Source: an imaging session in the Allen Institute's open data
# The neuron that fired best when it did not count

For twenty minutes, one excitatory neuron in a mouse's motor cortex controlled a water spout. It earned water on 56 of 81 trials, which looks like mastery. Yet its activity before the task would have earned about as much, and most of its longest, brightest bursts came between trials. There they moved nothing and delayed the next chance to drink, using up almost a fifth of the session.

Other cells in the same patch of cortex followed the task closely. One group came on in a staggered order as trials opened, and most of its members fired again when the spout approached. Most cells fell quiet while the mouse drank, and a few marked its last lick. The session shows a circuit that tracked the routine of the task while showing little sign of recruiting the one cell that mattered.

## The circuit and the task

Layer 2/3 of motor cortex is a network of excitatory pyramidal cells and inhibitory interneurons that lies upstream of the main output layer. In the whisker region of mouse motor cortex, its projection to layer 5 is the strongest local excitatory pathway (Hooks and colleagues, PLoS Biology, 2011). A brain-computer interface bypasses that route and ties reward directly to one chosen cell, the conditioned neuron. To improve, the brain must find a way to drive that cell.

Mice often do so within minutes. In a study of this task, success rose by 23% on average by the fortieth trial, and the conditioned neuron's response roughly doubled (Daie and colleagues, bioRxiv preprint, 2026). Those authors deliberately chose active cells with little response to the start of a trial.

The mouse here was a head-fixed, ten-month-old female whose excitatory neurons made the calcium indicator GCaMP6s. Twenty cells picked by the experimenter were followed about 125 micrometres deep in primary motor cortex, 19 times a second. Their activity is given as the percentage rise in fluorescence above rest, a slow and indirect measure of spiking that includes some glow from surrounding tissue.

On each trial the spout withdrew and, 0.18 seconds later, a tone sounded. Whenever the conditioned neuron rose above a fixed threshold, initially about 60% over rest, the spout stepped closer, faster the brighter the cell. If it covered 6 millimetres within ten seconds, a lick released water. Between trials the cell could not move the spout. After a pause of several seconds, the next trial began only once the cell had been quiet for half a second. The pause included a slot reserved for light stimulation, but none is recorded for this session, and the cell burst no more often in it.

The cells were also imaged for nearly four minutes before the task. In between came 25 trials with only six rewards, for which no activity was saved and in which a different cell was probably in control. The mouse's earlier training is unknown.

## Ordinary activity was enough to earn the water

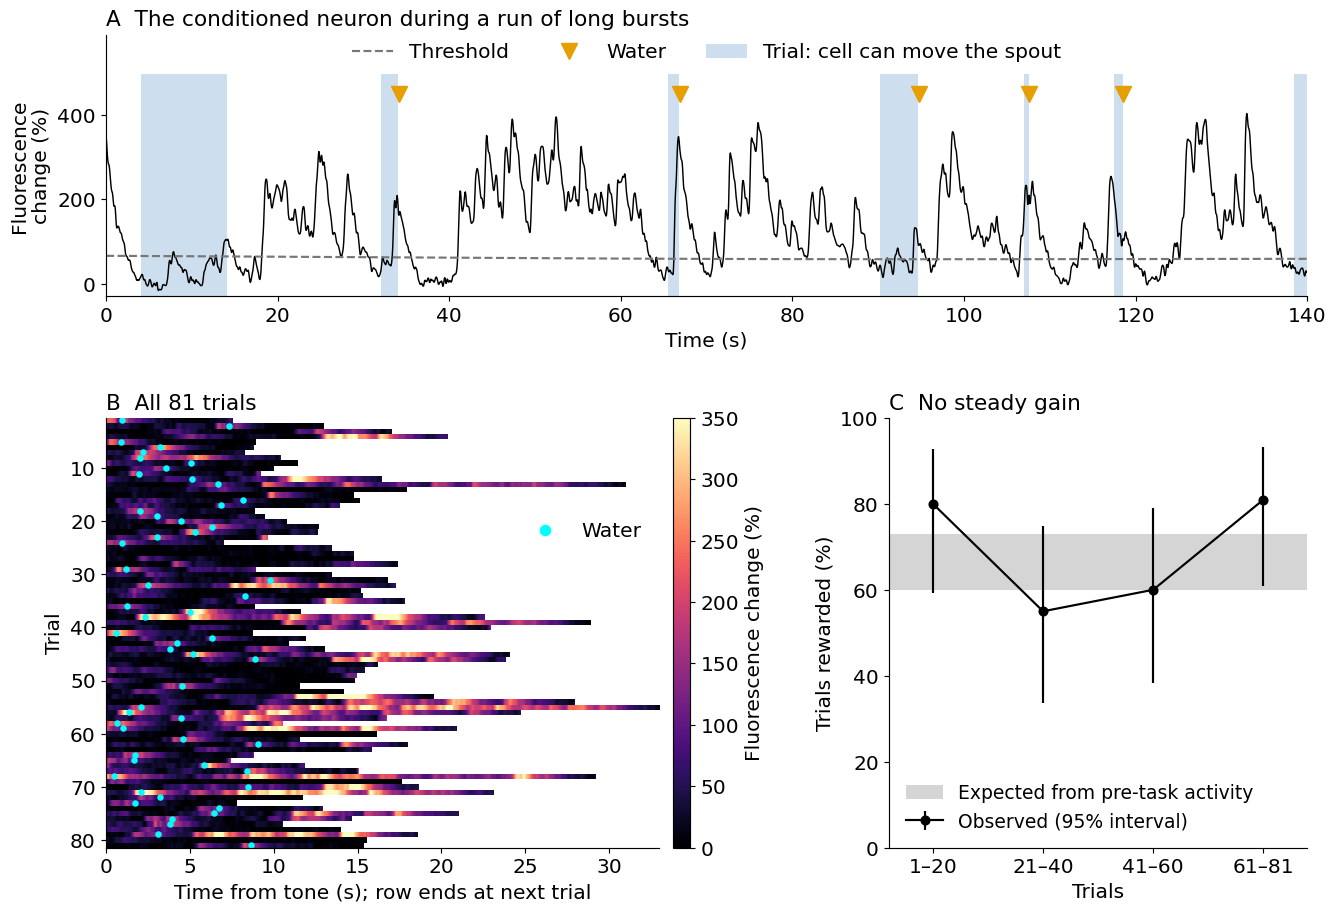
*A: the conditioned neuron during a stretch chosen for its long bursts. B: every trial; long bright rows are bursts that held up the next trial. C: success across the session, against a rough expectation from the cell's earlier activity.*

The conditioned neuron succeeded on 69% of trials, typically bringing the spout within reach in 3.7 seconds. It did so in sudden runs: on a typical rewarded trial, 83% of the spout's steps fell in the final second.

It did not improve steadily. It won 27 of the first 40 trials and 29 of the last 41, with a slump in the middle. Its mean activity during trials was 36% in the first half and 40% in the second, with no trend from trial to trial. Played through the same rule, its activity from before the task, which held only 19 bursts, would have won roughly 60 to 73% of trials, depending on where the imaginary trials begin. Trials started at random quiet moments of the task itself would have won 61%, and the real score lies within the chance spread around that figure.

Two things may have concealed a modest gain. The cell's resting fluorescence faded by about 12%, making the fixed threshold harder to reach. Without that fading it would have won about four more trials in the second half, against one more in the first. The mouse also seemed to grow less thirsty, with drinking bouts shrinking from 3.9 seconds in the first quarter of rewards to 2.5 in the last.

A plausible reason for the flat performance is that the cell was already active enough. When chance bursts pay on two trials in three, there is little pressure to find anything better.

## Bursts began alike and ended differently

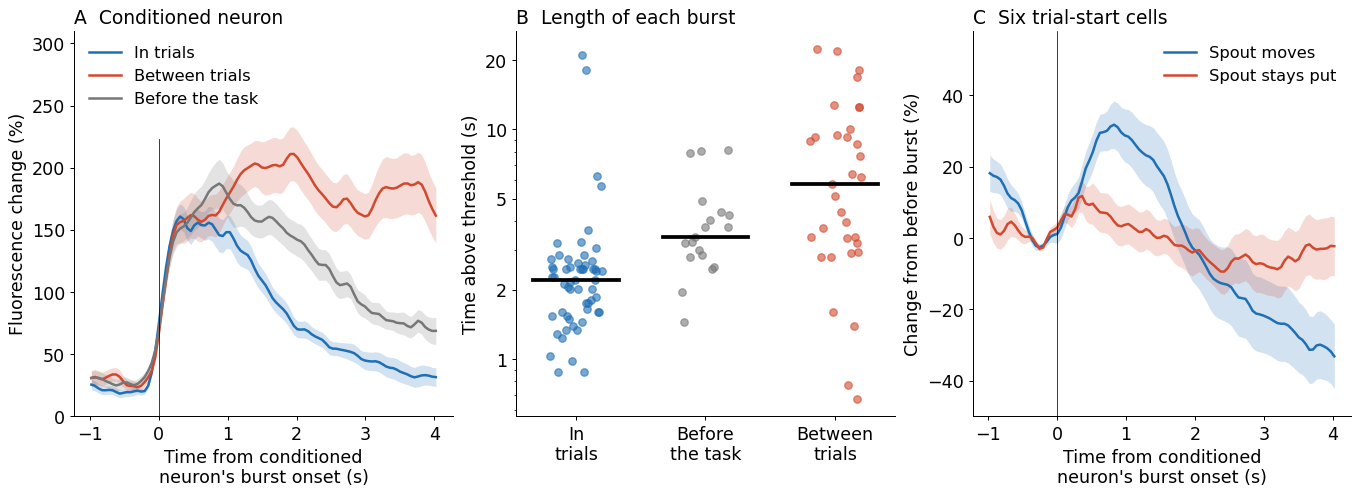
*A: the conditioned neuron's average burst in three settings. B: individual bursts, with medians in black. C: the response of six other cells to those bursts, discussed further below. Shading shows standard errors.*

When quiet, the conditioned neuron launched a burst, meaning a rise to at least about twice its resting brightness, 8.3 times a minute during trials. It did so 7.1 times a minute between trials and 7.4 times a minute before the task. Bursts were somewhat more frequent in a trial's first three seconds, about 10 a minute, but on the whole being connected to the spout made little difference to how often they began. Nor did it change their opening. In the first half second they reached about 150% in all three settings.

After about a second the bursts parted ways. The 57 that began during trials lasted a median of 2.2 seconds and peaked at about 170%. The 33 that began between trials lasted 5.8 seconds and peaked at about 290%. Eighteen of these ran for more than five seconds, and the longest for over 22. They rose again and again, so they reflect renewed firing and not just the slow decay of the indicator. Bursts before the task were intermediate, at 3.4 seconds.

The long bursts were costly. They held up trials for 234 seconds, or 19% of the session, and ten delays exceeded ten seconds. Of all the cell's above-threshold signal, 73% fell in the waiting periods, the time between trials not spent drinking, and only 12% in trials. The rules exaggerate this contrast, because activity ends a trial but prolongs a wait.

Success may have cut bursts short. In rewarded bursts, water arrived a median of 0.8 seconds after onset, just before the two kinds of burst diverged, and drinking usually silenced this cell. Six bursts that began just before a tone and went on to earn water also ended early, after about three seconds. The brake could equally be the mouse's reaction to the moving spout, since the weaker trial bursts that earned nothing lasted only 1.4 seconds.

Interruption cannot be the whole story. Bursts before the task met no water or trials, yet the longest lasted eight seconds, which a third of those between trials exceeded. Something about waiting seems to have sustained the cell. The long bursts came while the brain was almost motionless, so stillness is a better candidate than struggling.

The total delay grew from 80 seconds in the first half to 154 in the second, and the cell's overall activity from about 60% to 80%. Daie and colleagues also saw waits lengthen as mice learned. It is tempting to guess that reward was making the cell more excitable without teaching it when to fire. But the extra delay rests on a few episodes and is not statistically reliable (p = 0.2), and a mouse settling into rest could produce it too.

## A staggered sequence opened the trial

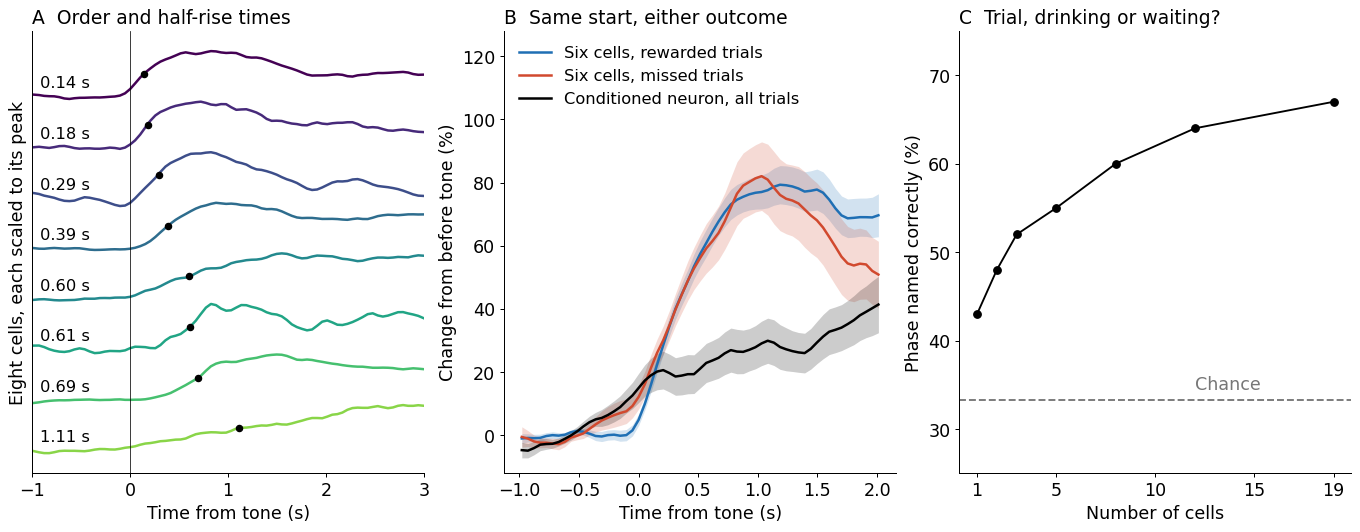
*A: average responses of eight cells to the start of a trial; dots mark half of the peak. B: six of them averaged, beside the conditioned neuron. C: how well groups of other cells identified the phase of the task.*

Nine of the 20 cells became more active when a trial began, and four became less active. The eight strongest responders reached half of their peak at 0.14, 0.18, 0.29, 0.39, 0.60, 0.61, 0.69 and 1.11 seconds after the tone. The first ones jumped and then sagged, while the last climbed for nearly three seconds. Their average order was almost identical on odd and even trials (rank correlation 0.95) and similar in both halves of the session. Single trials were looser: typically six of the eight took part, and a pair kept its usual order about 70% of the time.

Six cells, called the trial-start cells here, responded most consistently. Together they rose on 95% of trials, by 72% in the first twenty trials and 70% in the last twenty. They were also loosely linked before the task, with an average pairwise correlation of 0.28, against 0.10 for all pairs. The day's conditioning therefore did not create the group.

The tone may not be their main trigger. The earliest cell was already rising as it sounded, which points to the spout's withdrawal just beforehand. The group rose by 76% after a rewarded trial, by 44% after a miss, when the spout had less far to withdraw, and by only 21% after the four trials in which it had never advanced. The mouse may, however, have been less attentive after failing.

The sequence probably accompanies a movement. The brain shifted by an average of 1.6 micrometres after the trial began, against 1.0 at random moments, and larger shifts went with larger responses (correlation 0.42). Image motion alone is a poor explanation. The cells had different onsets, and on the 20 trials with almost no measured shift they still rose by 43%.

The conditioned neuron took no clear part. It drifted up by 26% after the tone, but it rose by 25% after comparable quiet moments anywhere in the session, and trials could only start when it was quiet. The trial-start cells, for their part, rose by the same 67% on rewarded and missed trials.

One fragile result cuts the other way. On trials still undecided after 1.5 seconds, the other 19 cells' activity up to then weakly predicted success, scoring 0.69 on held-out trials, where 0.5 is chance and 1 is perfect (p about 0.02). With the quickest wins included, the score was an unreliable 0.6. Activity before the tone predicted nothing reliably. Some part of the sequence, or the engagement it reflects, may have helped a little.

## The trial-start cells followed the conditioned neuron when the spout moved

If the trial-start cells drove the rewarded bursts, they should have risen first. They did the opposite. For the 34 bursts that began at least two seconds into a trial, the spout took its first step about 0.08 seconds after the threshold crossing. The trial-start cells then rose by 29%, lagging the conditioned neuron by 0.36 seconds (95% interval 0.26 to 0.49). The cell that led the opening sequence responded most, rising by 82%, while one of the six did not respond.

Bursts well before the next trial offer a natural control, since they began just as strongly but moved nothing. After 23 such bursts the trial-start cells rose by only 5%, reliably less than in trials (p = 0.005). Before the task the figure was 4%. Water was not required. Nine bursts that moved the spout without earning a reward were followed by a rise of 62%, against only about 15% for rewarded bursts, after which the mouse began to drink.

The simplest reading is that these cells were coupled to the conditioned neuron through the outside world. The neuron fired, the spout moved, the mouse sensed it and reacted, and the trial-start cells reported that sensation or reaction. The brain also shifted after bursts in trials and not after those between them. The same cells would then be responding to spout movement in both directions, away and back. A shared command that operates only in trials, and reaches the conditioned neuron first, remains possible. Moving the spout independently of the cell would separate the two accounts.

## Drinking quieted most cells, and a few marked its end

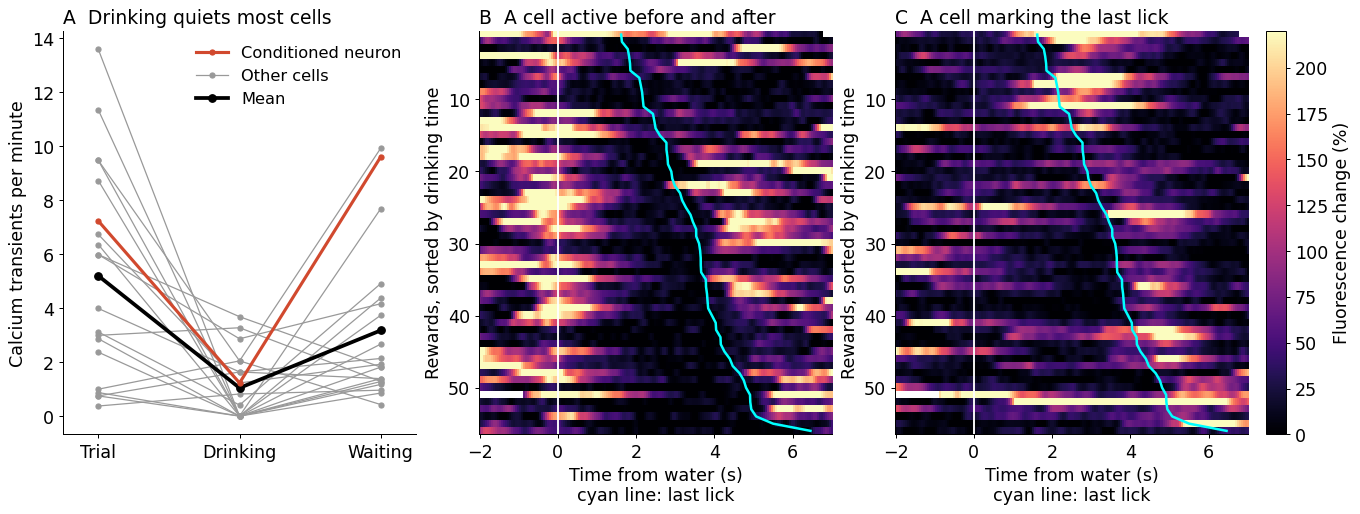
*A: each cell's rate of large calcium transients in three phases of the task. B and C: two cells across all 56 rewards, ordered by how long the mouse licked.*

Licking is vigorous movement, here 7.6 licks a second for a median of 3.5 seconds. Yet it was the quietest time for these motor cortex cells. Thirteen of the 20 were reliably suppressed and only one was reliably more active. Large calcium transients fell from 5.2 per cell per minute in trials to 1.0 in the midst of drinking (1.7 counting each bout's edges), well below the 3.2 of waiting periods. The conditioned neuron dropped to 1.2 a minute, from 7.2 in trials and 9.6 while waiting.

The suppression crossed the divide between cells that preferred trials and cells that preferred waiting. An apparent equipment artefact dimmed the cells by about 4% for part of each pause, far too little to explain it. It was the transients that disappeared.

Four cells then fired as drinking ended, most strongly about 0.3, 0.3, 0.6 and 0.8 seconds after the last lick. Bouts lasted anywhere from 1.6 to 6.5 seconds, and these cells tracked the actual end of each bout better than a fixed delay from the water (p < 0.005 for each). Three of them also belonged to the opening sequence. They may mark changes of action or posture, whichever event prompts the change.

One cell looked like a reward detector, rising just after 88% of rewards. But only 27% of its transients fell in the second after water, and it was among the cells most closely tied to brain motion. A movement that often accompanies the first licks would explain it equally well.

A reasonable guess is that this patch serves body parts other than the tongue, which are held still during drinking. Its cells could lose their excitatory input at that time or be actively inhibited.

## The phase of the task was shared, but much activity was private

No single cell said much about whether the mouse was in a trial, drinking or waiting. From one second of activity, an average cell identified the phase correctly 43% of the time in held-out stretches of the session, where chance was 33%. Three cells reached 52%, eight reached 60%, and all 19 besides the conditioned neuron reached 67%. The best single cells managed 53%. The gain from adding cells is what one would expect if each fires on only some of the occasions that suit it.

Nearly every cell was modulated by a task event, though some mainly by falling silent. They differed greatly in how much they shared. For four of the trial-start cells, the rest of the sample predicted 51 to 68% of their fluctuations, although two of them may partly overlap in the image. For eleven cells it predicted less than 10%. The conditioned neuron was one of these, at 5%, and its correlation with every other cell lay within about 0.17 of zero. This independence also argues against a common background glow as the source of its bursts.

The cell that had probably controlled the spout in the earlier, poorly rewarded block was another independent one. It too preferred the waiting periods and went silent in drinking. Its mean activity halved from the first third of the session to the last, from 96% to 47%. That could be the fading of an abandoned strategy, but another cell with no known role also halved, so ordinary drift is as likely.

## What this suggests about learning

Daie and colleagues propose that learning in this task reroutes activity present before a trial towards the cells that drive the conditioned neuron. This session cannot test that, since it measured no connections and its clearest group fired after the trial began. It does show a reliable response to the trial beside a cell capable of bursts far larger than the task required, with little sign that the first drove the second.

The evidence comes from twenty hand-picked cells in one mouse on one day, with body movement inferred only from licks and brain motion. Within those limits, the clearest influence of the task on the conditioned neuron was on how long its bursts lasted. A 69% success rate was not enough to show that the mouse had learned to start them.

